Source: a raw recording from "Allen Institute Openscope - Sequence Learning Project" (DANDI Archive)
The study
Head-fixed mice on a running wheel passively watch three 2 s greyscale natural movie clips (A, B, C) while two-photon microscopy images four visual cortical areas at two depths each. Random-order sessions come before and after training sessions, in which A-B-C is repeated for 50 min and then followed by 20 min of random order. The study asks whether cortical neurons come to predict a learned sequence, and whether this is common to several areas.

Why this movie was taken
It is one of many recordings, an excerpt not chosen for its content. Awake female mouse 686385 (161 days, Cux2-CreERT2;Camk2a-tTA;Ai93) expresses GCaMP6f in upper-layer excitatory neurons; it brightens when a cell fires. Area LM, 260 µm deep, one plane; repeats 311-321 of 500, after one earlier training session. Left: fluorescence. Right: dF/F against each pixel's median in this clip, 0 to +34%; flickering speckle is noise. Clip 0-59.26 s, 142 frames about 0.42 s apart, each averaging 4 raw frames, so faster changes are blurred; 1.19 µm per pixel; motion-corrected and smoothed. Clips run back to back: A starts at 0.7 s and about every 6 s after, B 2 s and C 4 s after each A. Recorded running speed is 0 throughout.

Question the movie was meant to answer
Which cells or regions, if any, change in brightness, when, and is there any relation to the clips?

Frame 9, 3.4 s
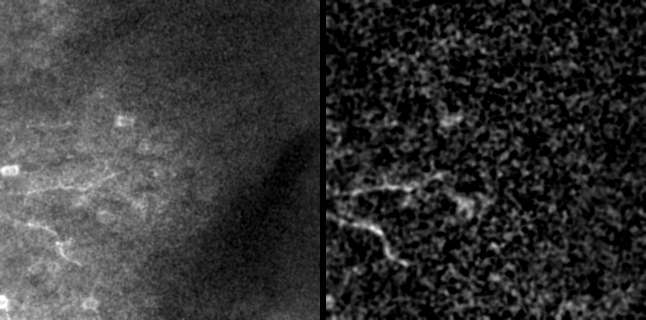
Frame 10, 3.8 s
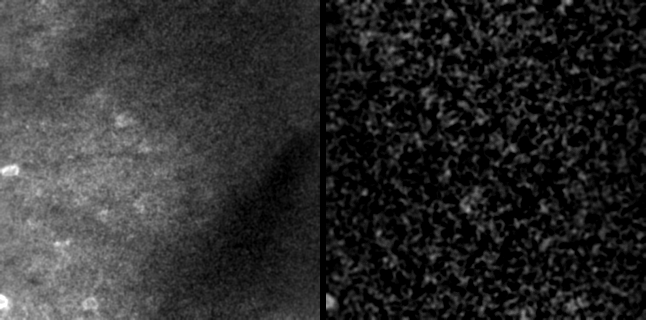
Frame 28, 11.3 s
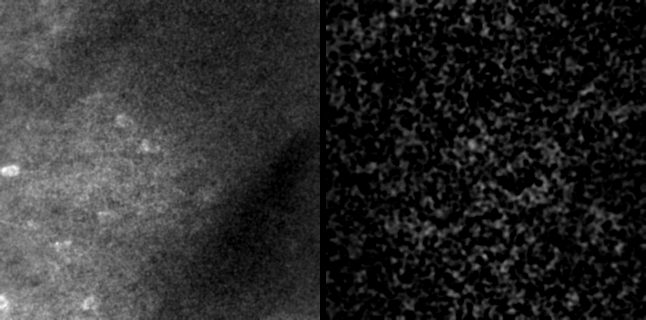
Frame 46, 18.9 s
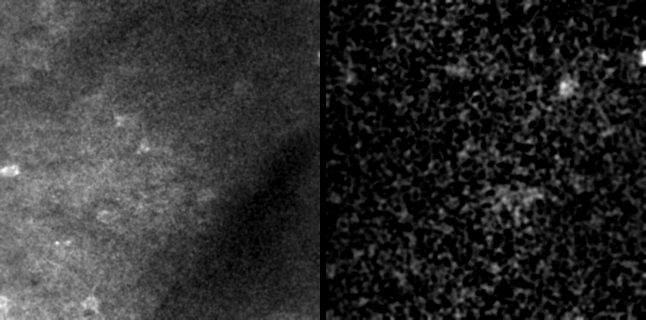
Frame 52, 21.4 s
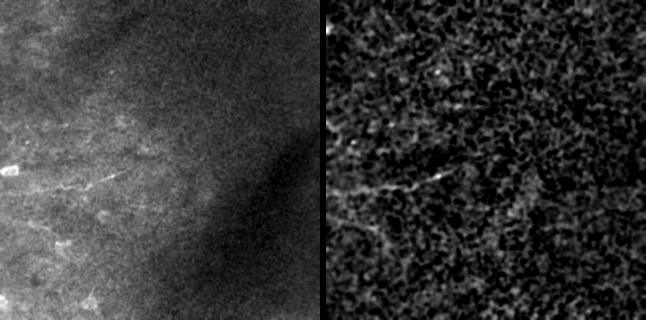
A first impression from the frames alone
A neuron called unreliable may repeatedly prefer early B. Seen: this site is bright at 2.9 s and strongly at 14.7-15.1 s. The contact sheets also show a weak soma-sized rise at the same place at 33.6, 39.5 and 51.3 s. All of these fall from the A-to-B change to about 0.8 s into B, in passes 1, 3, 6, 7 and 9. The exception is a weak rise at 4.6-5.0 s, as B gives way to C. The notes judged the cell from its first events and did not collect the weak ones. Inference: it may be a low-probability early-B responder whose spike count varies, with only some trials crossing threshold. Because 14.7 s lies at or just before B onset, an expectation component cannot be excluded. Main caution: diffuse dF/F is also high in early B, so the weak rises could be neuropil contamination.

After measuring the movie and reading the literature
Neuron fires unreliably after two clips begin
One visual-cortex neuron that looked erratic brightened around the start of movie clip B in 5 of 10 repeats, and six days later a cell at the same place did so early in both clip B (4 of 10) and clip C (6 of 10), so it looks like an unreliable movie responder rather than a cell that prefers only B.

A cortical neuron that answers only some repeats of a movie can look random when its first few events are read singly. The reader proposed that one LM soma is a low-probability responder to early B. This is one cell, ten passes per A-B-C movie.

Two tests the claim needs did not support it. In the random-order movie only 1 of 6 analysed B onsets gave a response, and B or C did not beat A or grey (4/18 against 1/11, p 0.62); the mouse also ran there. And the B latency is not fixed: peaks fall at -0.04 to 0.71 s on the first day and 0.75 to 1.08 s six days later. Averaging over all 500 repeats could not be done from this excerpt.

What is seen is nevertheless more than noise. After local neuropil subtraction, 5 of 10 passes exceed z 2.4 around B onset (3 of 10 exceed z 3 with a fixed ROI). None of 399 displaced patches matched the cell at the three weak frames, and early B survives leaving out the two strong passes (p 0.0035). Over all phases p is 0.0008, about 0.01 after allowing for the 12 somata tested. Motion is at most 0.40 px. Neuropil does peak in B, but mostly later.

A cell at the same registered place appears six and seven days later (masked-patch correlation 0.86 and 0.85). In the later A-B-C movie it exceeds z 3 in 4 of 10 early-B, 6 of 10 early-C and 0 of 9 early-A windows, with an ROI not chosen by its activity; no decoy of 537 does as much. Most of this is in the first 30 s. So 'prefers early B' is too narrow, and the first clip's 'exception' at the B-to-C change may be the C response. That C grew between days is not established (p 0.14).

Projection is not an issue (one plane), but averaging is: each frame pools four raw frames, so the event stamped just before B may have begun after it. Expectation therefore stays open. One strong random-order response came to a B that followed C, so A before B is not always needed. The one-minute excerpts make every rate uncertain. That movie content drives the cell, and that size reflects spike count, is inferred.

Other somata here are also weakly phase-locked, so the cell is not special. The nearest paper opened, PMC8397750, describes sparse V1 movie episodes with variable gain, separate within a neuron; PMC8397766 adds peaks that come and go. What is left as new is one LM example. The record reports no such result and no paper on the dataset was found.

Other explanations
1. Pure early-B preference: about 7%. Supported in the main clip alone (B 5/10 at z 2.4), but early C is at least as frequent six days later (6/10 against 4/10). A real change of tuning between days would rescue it for day one.
2. Expectation of B in the learned sequence, as a contributor: about 10%. For: frame 36 is stamped just before B; pass 1 rises from 2.1 s; first-day peaks are earlier than later-day ones. Against: each frame averages about 0.42 s, so if the stamp marks the first raw frame, frame 36 contains 0.33 s of B; if it marks the centre, that event began before B. I could not tell which. One strong B response followed C. Anticipation should also grow, not recede, with training, but later-day peaks are later.
3. Neuropil contamination: about 5%. Against: ring subtraction and decoys. Neuropil does peak in B.
4. Chance clustering of spontaneous bursts: about 7%. For: ten passes, variable latency, 1 of 6 in random order. Against: shuffles in two movies. Any single rise at z about 2.5 could be spontaneous.
5. A different or overlapping cell on the later days: about 5%. Against: a patch with the cell masked registers at 0.86 and 0.85 and predicts the position within 1 px. Depth was not verified.
6. Arousal or eye movements gating the gain: not testable here.
Rivals can act together, so these do not sum to one.

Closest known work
Nearest: PMC8397750 (opened at passages). V1 L2/3 neurons respond to repeated natural movies in sparse episodes, precise in movie time but with gain that changes over weeks, differently for episodes of the same neuron (1404 neurons with more than one episode). Same: unreliable, time-clustered responses, more than one per cell. Differs: V1, GCaMP6s, 30 trials per session; here LM, GCaMP6f, a trained three-clip loop, one cell, 6 days. Their episodes are fixed in time; the B latency here shifts by about 0.5 s. What is left as new is only one LM example.
PMC8397766 (opened at passages): individual movie response peaks appear and vanish across sessions in V1. Same: volatile peaks of a tracked cell. Differs: populations over weeks; the day-to-day change here is not established.
PMC10849505 (opened at passages): trained sequence in V1 L2/3; raised activity at omitted elements, little substitution error. Relevant to expectation; differs in area, stimuli and omissions.
PMC7018721 (abstract opening only): sparse, trial-variable responses to natural images in V1.

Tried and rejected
- Neuropil: slope-fitted and unit-weight subtraction gave the same result. Fixed circular ROI instead of the activity-defined one kept it, with fewer passes over z 3 (3/10).
- Motion: at most 0.40 px, unrelated to events; no identical consecutive frames.
- Uniqueness of the cell: rejected. Of 11 other somata in the main clip two have best-phase p<0.01 (p 0.0055, 0.0063; later phases), and of 12 in the later movie two do, one with early A in 6/9, one with early B in 4/10. Weak phase-locked responders are common here.
- B and C linked per pass: Spearman 0.67 (p 0.05) first day, 0.20 (p 0.58) later; rejected.
- Clip selectivity in random order: 4/18 against 1/11, p 0.62; uninformative.
- C rate change across days: p 0.14; B rate change p 1.0; not claimed.
- Fixed B latency across days: rejected.
- Movies of other mice were not opened, since the claim concerns one cell.

